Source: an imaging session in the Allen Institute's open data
# Strong moving gratings turn down most inhibitory neurons in the upper visual cortex

Inhibition in the cortex is usually pictured as rising with the input: a stronger stimulus excites more pyramidal cells, and they recruit more interneurons. In one patch of primary visual cortex in one awake mouse, most interneurons did the reverse. Of 547 inhibitory cells, 78% lost activity during high-contrast drifting gratings while the mouse sat still, and only 16% gained it. The population was considerably more active in front of an empty grey screen than during the strongest stimulation.

The speed of the pattern mattered as much as its contrast. Fast gratings suppressed the majority most deeply, and they drove only about one cell in ten. These cells lay mostly deep, and their response held up for as long as the grating lasted.

## The circuit and the experiment

Cortical interneurons fall into a few families. Parvalbumin (PV) cells inhibit the bodies of pyramidal cells, and somatostatin (SST) cells inhibit their dendrites. VIP cells mainly inhibit SST cells, which inhibit them in return. Neurogliaform cells and their relatives dominate layer 1, and PV and SST cells become more common with depth. Because interneurons inhibit each other, a stimulus that excites some of them can silence others.

In this five-month-old male mouse, the calcium indicator jGCaMP8s was targeted to inhibitory neurons of all families. The cells were imaged about 11 times a second at eight depths from 40 to 320 µm, in a column 400 µm wide that runs from layer 1 to roughly the bottom of layer 2/3. Their families are unknown, so every assignment below is a guess. Pyramidal cells were not recorded.

The mouse belonged to a learning study but had no task in this session. It watched 1,093 coarse gratings drifting in eight directions, each lasting 2 s and followed by 1 s of grey. In two 14-minute blocks, contrast varied from 5% to 80% while the bars drifted at one cycle per second (1 Hz). In two others, contrast stayed at 80% and the drift rate varied from 1 to 15 Hz. Six minutes of grey divided the session in half. The mouse ran for 13% of the time.

Activity here means fluorescence as a percentage above a cell's baseline, and changes are in percentage points. A response is the last second of a grating compared with the half second before it began. Numbers refer to the still mouse unless running is mentioned.

## 1. Suppression is the majority response

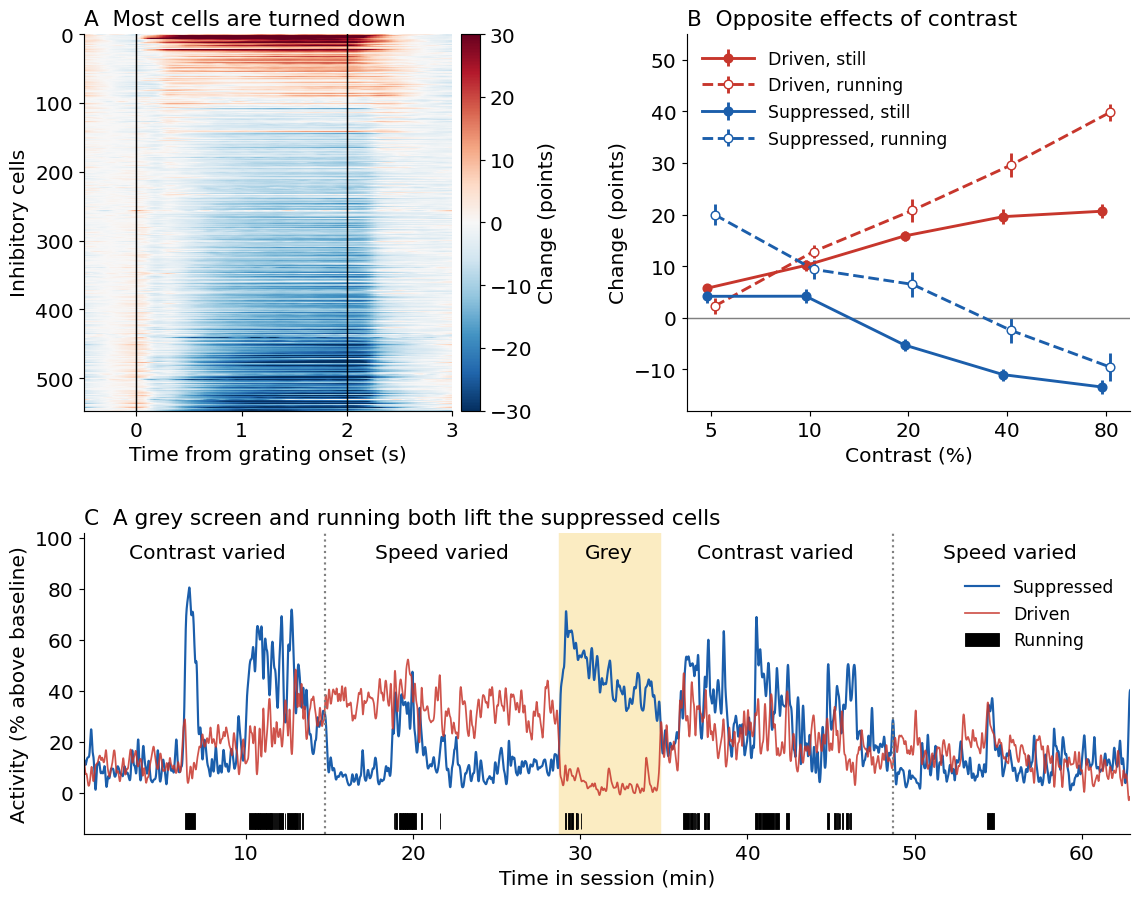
Gratings at 80% contrast, taken across all speeds, suppressed 428 cells, by a median of 11 points, and drove 85 cells, by a median of 10. The split was stable: 99% of the cells suppressed in the first half of the session also fell in the second. Panel A shows second-half responses with the cells in their first-half order. Suppressed cells made up 80–89% of the population at every depth down to 240 µm, and about 60% below that.

The two groups parted between 10% and 20% contrast (panel B, solid lines). Driven cells already gained 6 points at 5% contrast and levelled off near 20 points. The majority drifted up by 4–5 points during the faintest gratings, no more than when the screen stayed empty. They then lost 5, 11 and 13 points at 20%, 40% and 80% contrast. The orientation or direction of the bars mattered to 91% of driven cells and 47% of suppressed cells.

The fall belongs to the cell bodies. The surrounding mesh of inhibitory fibres also dimmed, but 405 cells remained suppressed when its glow was subtracted in full, and 469 were suppressed when it was ignored. The number of driven cells is less secure, ranging from 45 to 100 under the same two treatments.

Suppression by contrast is a known trait of VIP cells and was rare in the SST and pyramidal cells surveyed by Millman and colleagues (2020, eLife). A study of molecularly identified interneurons found most families predominantly excited by gratings, and only the Sncg family uniformly suppressed (Bugeon and colleagues, 2022, Nature). Four cells in five is far more than VIP and Sncg cells are likely to supply.

Duration may explain part of the gap, because that study's gratings lasted only half a second. Here, 44% of cells were excited in the first half second of a 1 Hz grating, and 72% when the mouse ran. Many of them then sank. At that study's rate of 2 Hz, however, suppressed cells outnumbered excited ones even in this early window, so the size or coarseness of the pattern may matter too.

## 2. Fast motion deepens the suppression and spares a deep minority

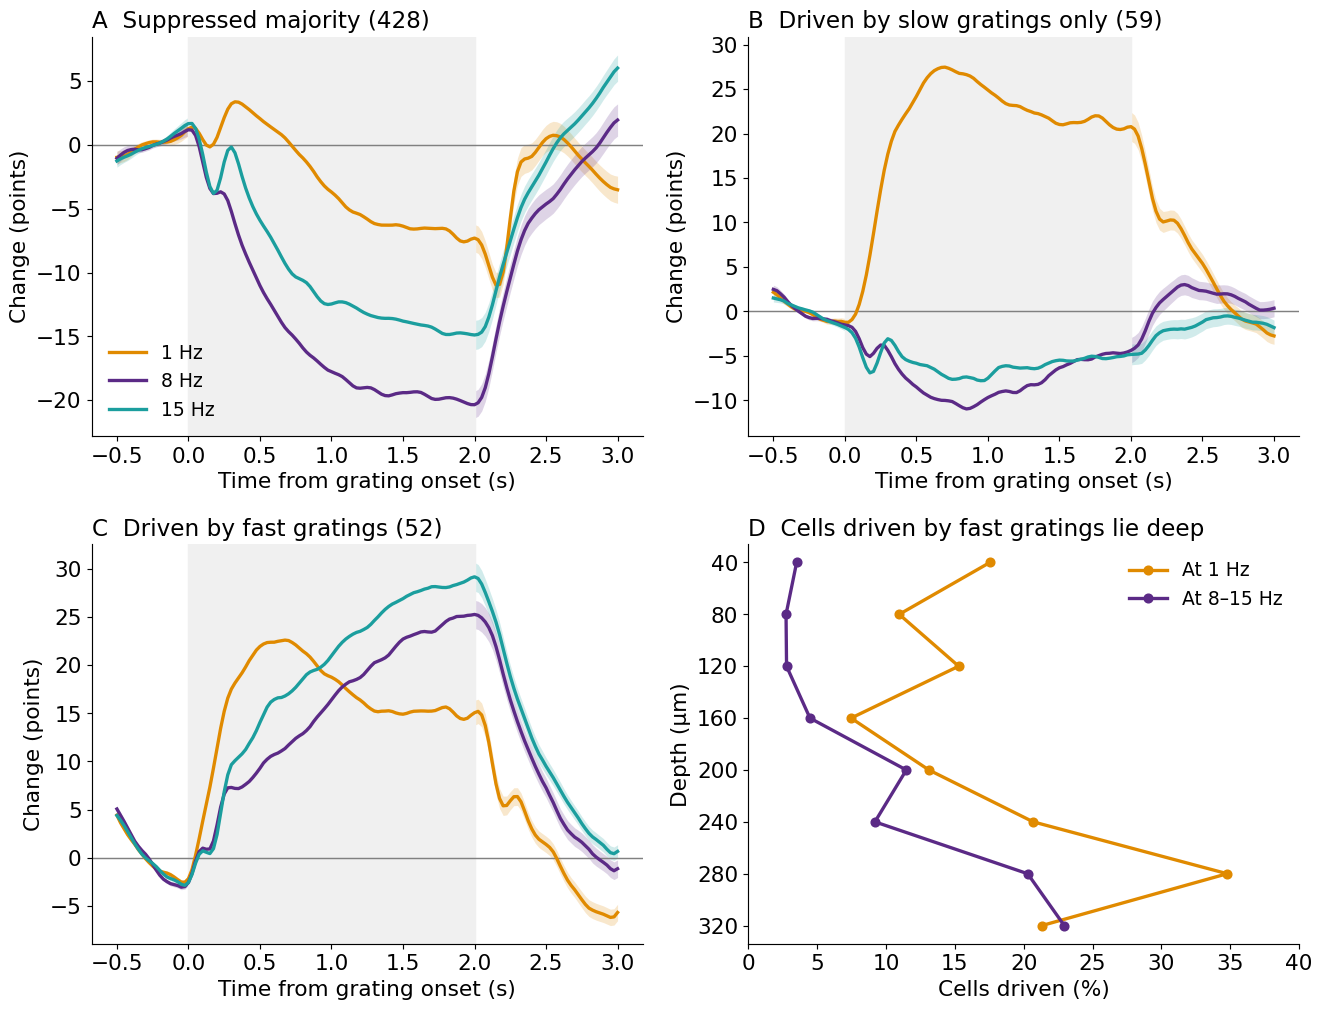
In the blocks that varied speed, the majority lost 6 points at 1 Hz, 9 at 2 Hz, 16 at 4 Hz and 20 at 8 Hz. At 15 Hz the loss eased to 14. Both blocks showed this profile. In these blocks, 1 Hz gratings suppressed 48% of all cells and drove 19%, whereas 8–15 Hz gratings suppressed 80% and drove 10%. The same 1 Hz grating suppressed 70% in the contrast blocks, partly because the cells started higher there.

Driven cells were of at least two kinds. Fifty-nine were driven by slow gratings but not by fast ones (panel B). They gained 22 points at 1 Hz and nothing at 4 Hz, and lost 7 points at 8 Hz, against a loss of 4 when the screen stayed empty. In 35 of them the response reliably reversed sign, so whether an interneuron counts as excited or suppressed can depend on how fast the scene moves.

The other kind, 52 cells, was driven by fast gratings, and most of these responded to slow ones as well (panel C). They made up 3% of cells in the upper 160 µm, 15% below that, and 22% at the two deepest levels (panel D).

Their time course changed with speed. At 1 Hz they peaked after 0.7 s and then sagged. At 8–15 Hz their fluorescence climbed until the grating ended, reaching 25–29 points. Forty-six of the 52 were brighter in the last half second of a fast grating than a second earlier, against only six for slow gratings. Their calcium signal takes about half a second to decay, however, and its build-up explains half or more of that late climb. Their firing probably adapts to slow gratings but holds steady, or grows slightly, during fast ones.

SST cells are the natural candidates. Other work shows that they favour large, high-contrast patterns, and that their excitatory synapses strengthen with repeated use. Such synapses could keep the response to a rapidly repeating input from fading.

## 3. The end of a slow grating triggers a rebound, but only at rest

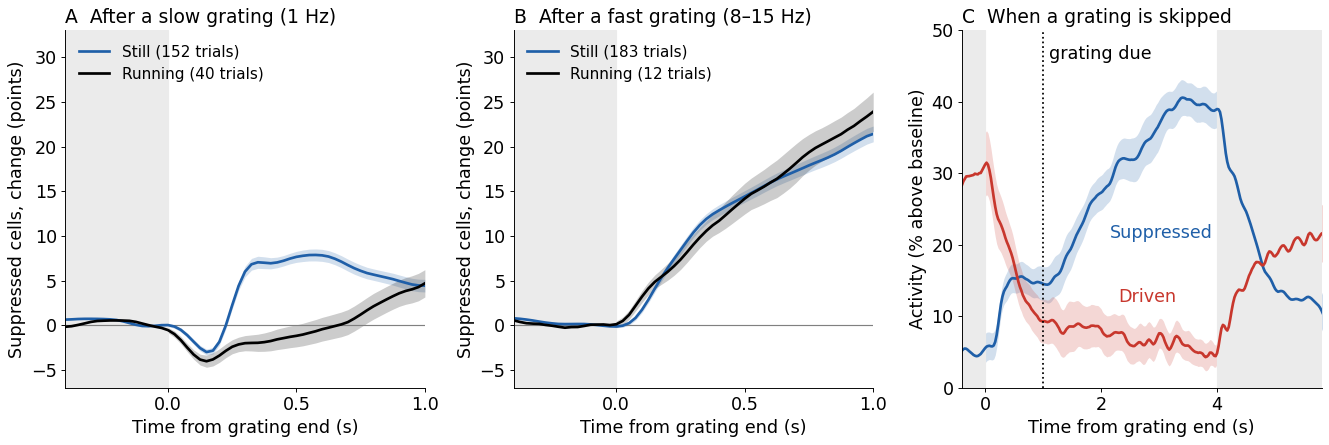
When a slow, high-contrast grating vanished, the suppressed cells first dipped by another 3 points, reaching a low at about 0.15 s. At about 0.25 s they jumped together, to 7.5 points above their level at the end of the grating (panel A). This rebound appeared on 87% of 152 trials, in 283 of the 428 cells, and at every depth. It needed a contrast of at least 40%.

During running the dip remained and the rebound was missing. Over 40 running trials the change in the same window was −0.6 points, and the difference from rest held in all four blocks. The cells also started much higher during running, which may contribute, since even at rest the rebound shrank when they started high.

Fast gratings ended differently (panel B). The cells rose at once, with no dip, and by much the same amount at rest and during running (12 and 11 points). Only 12 running trials support that comparison, but it argues that the cells of a running mouse still had room to rise.

Two processes therefore seem to follow a grating. One is a plain release from suppression, seen in both states. The other is a pause followed by a synchronous burst, seen here only at rest. Visual stimuli are known to evoke a 3–5 Hz rhythm in mouse visual cortex (Einstein and colleagues, 2017, Journal of Neuroscience), and a burst after a quarter of a second would fit its first cycle. That link is a guess, because imaging at this rate barely resolves such a rhythm.

## 4. An empty screen lets the majority climb and stay high

One second of grey was too short for the suppressed cells to recover. The sequence occasionally skipped a grating, leaving a 4 s gap, and 17 such gaps fell while the mouse was still. On average the cells paused at about 15% above baseline until the grating was due, then climbed to 40% by 3.5 s into the gap (panel C above). They rose in 16 of the 17 gaps. The next grating pushed them back down within a second.

VIP cells ramp up in a similar way when a familiar image is omitted (Garrett and colleagues, 2020, eLife). Here a ramp appeared in the average of most of the inhibitory population, with no task or reward. The pause before it might suggest expectation, but it followed only slow gratings; after fast ones the cells climbed straight through the due time. A fading rebound added to a slow recovery is the simpler explanation.

The six-minute grey period also favours recovery, because the cells went to about the same level and stayed high. The majority averaged 43% above baseline, against 11% in the preceding five minutes of gratings, and were still at 38% in the last minute. Driven cells fell from 34% to 3%. The population as a whole rose from 14% to 35%. In the few seconds recorded after the final grating, largely the same cells rose (a correlation of about 0.7 across cells).

On this reading, high activity is the resting condition of these interneurons, and the gratings hold it down. Their raw fluorescence was just as high in the brief grey that opened the session, which argues against a mere after-effect of long stimulation; the fitted baseline hides this in the first figure. Arousal may still add to the plateau. The mouse ran on and off from about 20 to 80 s into the long grey period, when activity peaked, although the cells had risen before it ran.

## 5. The two groups oppose each other only when a stimulus makes them

The simplest circuit would have the driven cells directly inhibit the rest. If that link dominated, the groups should also see-saw spontaneously, and they did not. In front of the grey screen their average activities had a correlation of +0.44, which shrank to between +0.1 and +0.2 when the glow of surrounding fibres was subtracted in full. During gratings, an unusually large response in the driven group did not predict deeper suppression of the majority (a correlation of 0.00 over 519 trials). The driven group as a whole also responded best at 1 Hz, where suppression was weakest.

A narrower version survives. The 12 most strongly driven cells, 11 of them at 200 µm or deeper, did vary weakly against the majority from trial to trial (−0.18). That relation was clear only in the first half of the session.

Spontaneous activity nevertheless carried the outline of the visual responses. Pairs of cells with similar responses to gratings tended to fluctuate together on grey (a correlation of 0.33 between the two measures). A cell's spontaneous partners at other depths were enough to tell a driven cell from a suppressed one in 82% of comparisons, where chance is 50%.

The groups thus look like distinct, loosely coupled networks, although a shared input could hide inhibition between them. One possible mechanism is that a few deep cells inhibit pyramidal cells as well as other interneurons, so that the majority lose their excitatory drive. Mouse cortex is known to be strongly recurrent, with inhibitory firing that depends heavily on local excitation (Sanzeni and colleagues, 2020, eLife). This session cannot separate added inhibition from withdrawn excitation.

## 6. Running lifts the majority and turns them towards faint gratings

Running raised the activity of 405 cells (74%). The suppressed group averaged 48% above baseline while the mouse ran during grating blocks, against 10–22% in the same blocks at rest. Running and an empty screen therefore lifted these cells to about the same height.

Strong gratings still pulled them down from that height. In the contrast blocks, 80% gratings cost them 9 points during running and 13 at rest. On the same trials, running doubled the response of the driven cells, from 20 to 40 points.

Faint gratings had the opposite effect (first figure, panel B, dashed lines). During running the majority gained 20 points at 5% contrast, over 32 trials, against 4 at rest. That was about twice their rise in the four gaps when a grating was skipped during running, and they fell back when the faint grating ended. Their switch from gain to loss moved up to between 20% and 40% contrast. VIP cells are known to respond to faint gratings and be suppressed by strong ones (Millman and colleagues).

Running thus raised the standing level of the majority and strengthened each group at its own end of the contrast range. Arousal signals such as acetylcholine, known to excite VIP and some layer 1 cells, could supply the first effect. Stronger visual input could supply the second.

## 7. A small, largely superficial group prefers the quiet, synchronized cortex

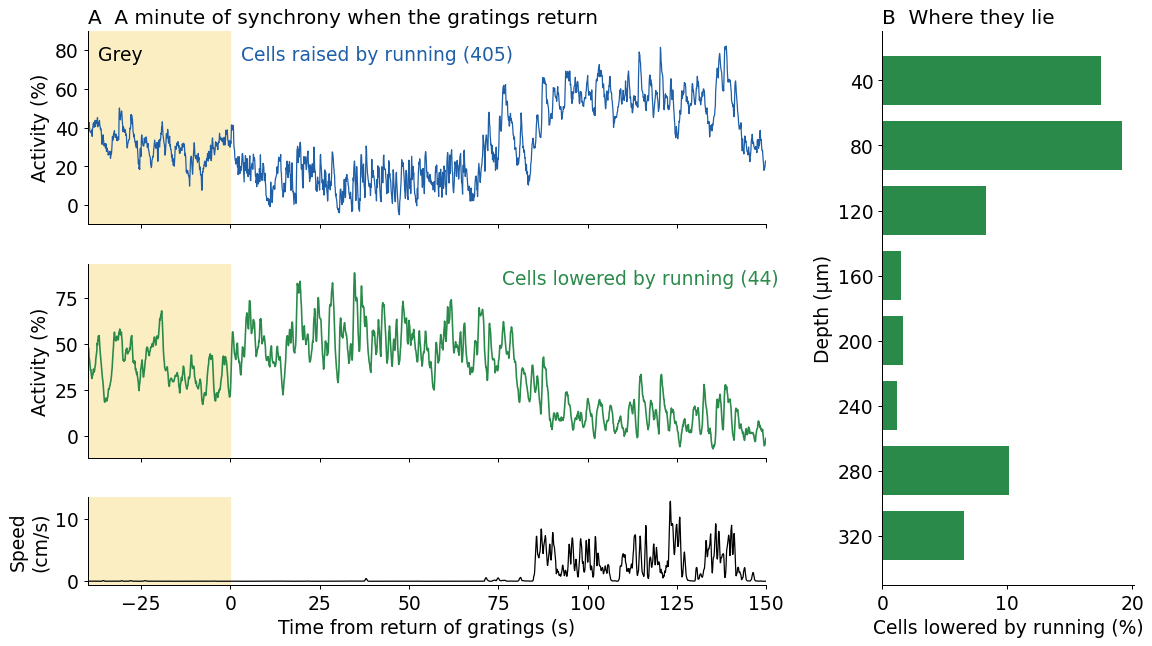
Forty-four cells (8%) lost activity during running, or about 30 by a stricter count. The 44 made up 18% of cells at 40–80 µm, only 3 of 215 cells at 160–240 µm, and 8% at the deepest two levels. Movement of the brain is unlikely to be the whole explanation, because they also tracked the state of the cortex when the mouse was still. They tended to be more active when the other cells fluctuated in step (a correlation of +0.38), while the cells raised by running became less active (−0.22).

One episode illustrates this. The return of the gratings after six minutes of grey might have been expected to alert the mouse. Instead it stayed still, and for about 70 s the interneurons flickered together at all depths. The average correlation between cells over fast fluctuations reached 0.21, against 0.12 for a typical minute and 0.09 during running.

The 44 cells rose from 35% to 52% above baseline during this episode, well above their usual level during gratings. The cells raised by running sank from 32% to 14%, which the return of the gratings alone would explain. Driven cells went on responding. The flicker then stopped, and about 15 s later the mouse began to run. The two groups changed places, to 12% and 56%.

This was a single event, and drowsiness is only a guess at its cause. The division of labour does match other work. Bugeon and colleagues found that a putative layer 1 type of VIP cell, some neurogliaform cells and PV basket cells are more active in resting, synchronized states than during running. The first two could account for the superficial cells here and the last for the deep ones. If so, inhibition near the cortical surface passes from one set of cells to another as arousal changes.

## How far this goes

These results come from one hour in one column of one mouse, and say nothing about change with learning. Calcium is an indirect measure of firing. It may under-report fast-spiking PV cells and favour cells that are bright at rest, so a majority of suppressed cells does not prove that pyramidal cells received less inhibition in total.

The focal plane drifted by 10–14 µm over the hour, which makes comparisons between distant blocks less secure than those within a trial. The logged stimulus times ran 20 s early and were realigned; latencies are good to about a tenth of a second. Which trials drifted at 8 and at 15 Hz is inferred from the order of the conditions. No pupil measurement was available, so arousal is inferred from running and synchrony.

Within those limits, sustained fast motion concentrated the inhibitory activity of this column into a small, deep set of cells. A much larger set was most active when the mouse ran or when there was little or nothing to see.

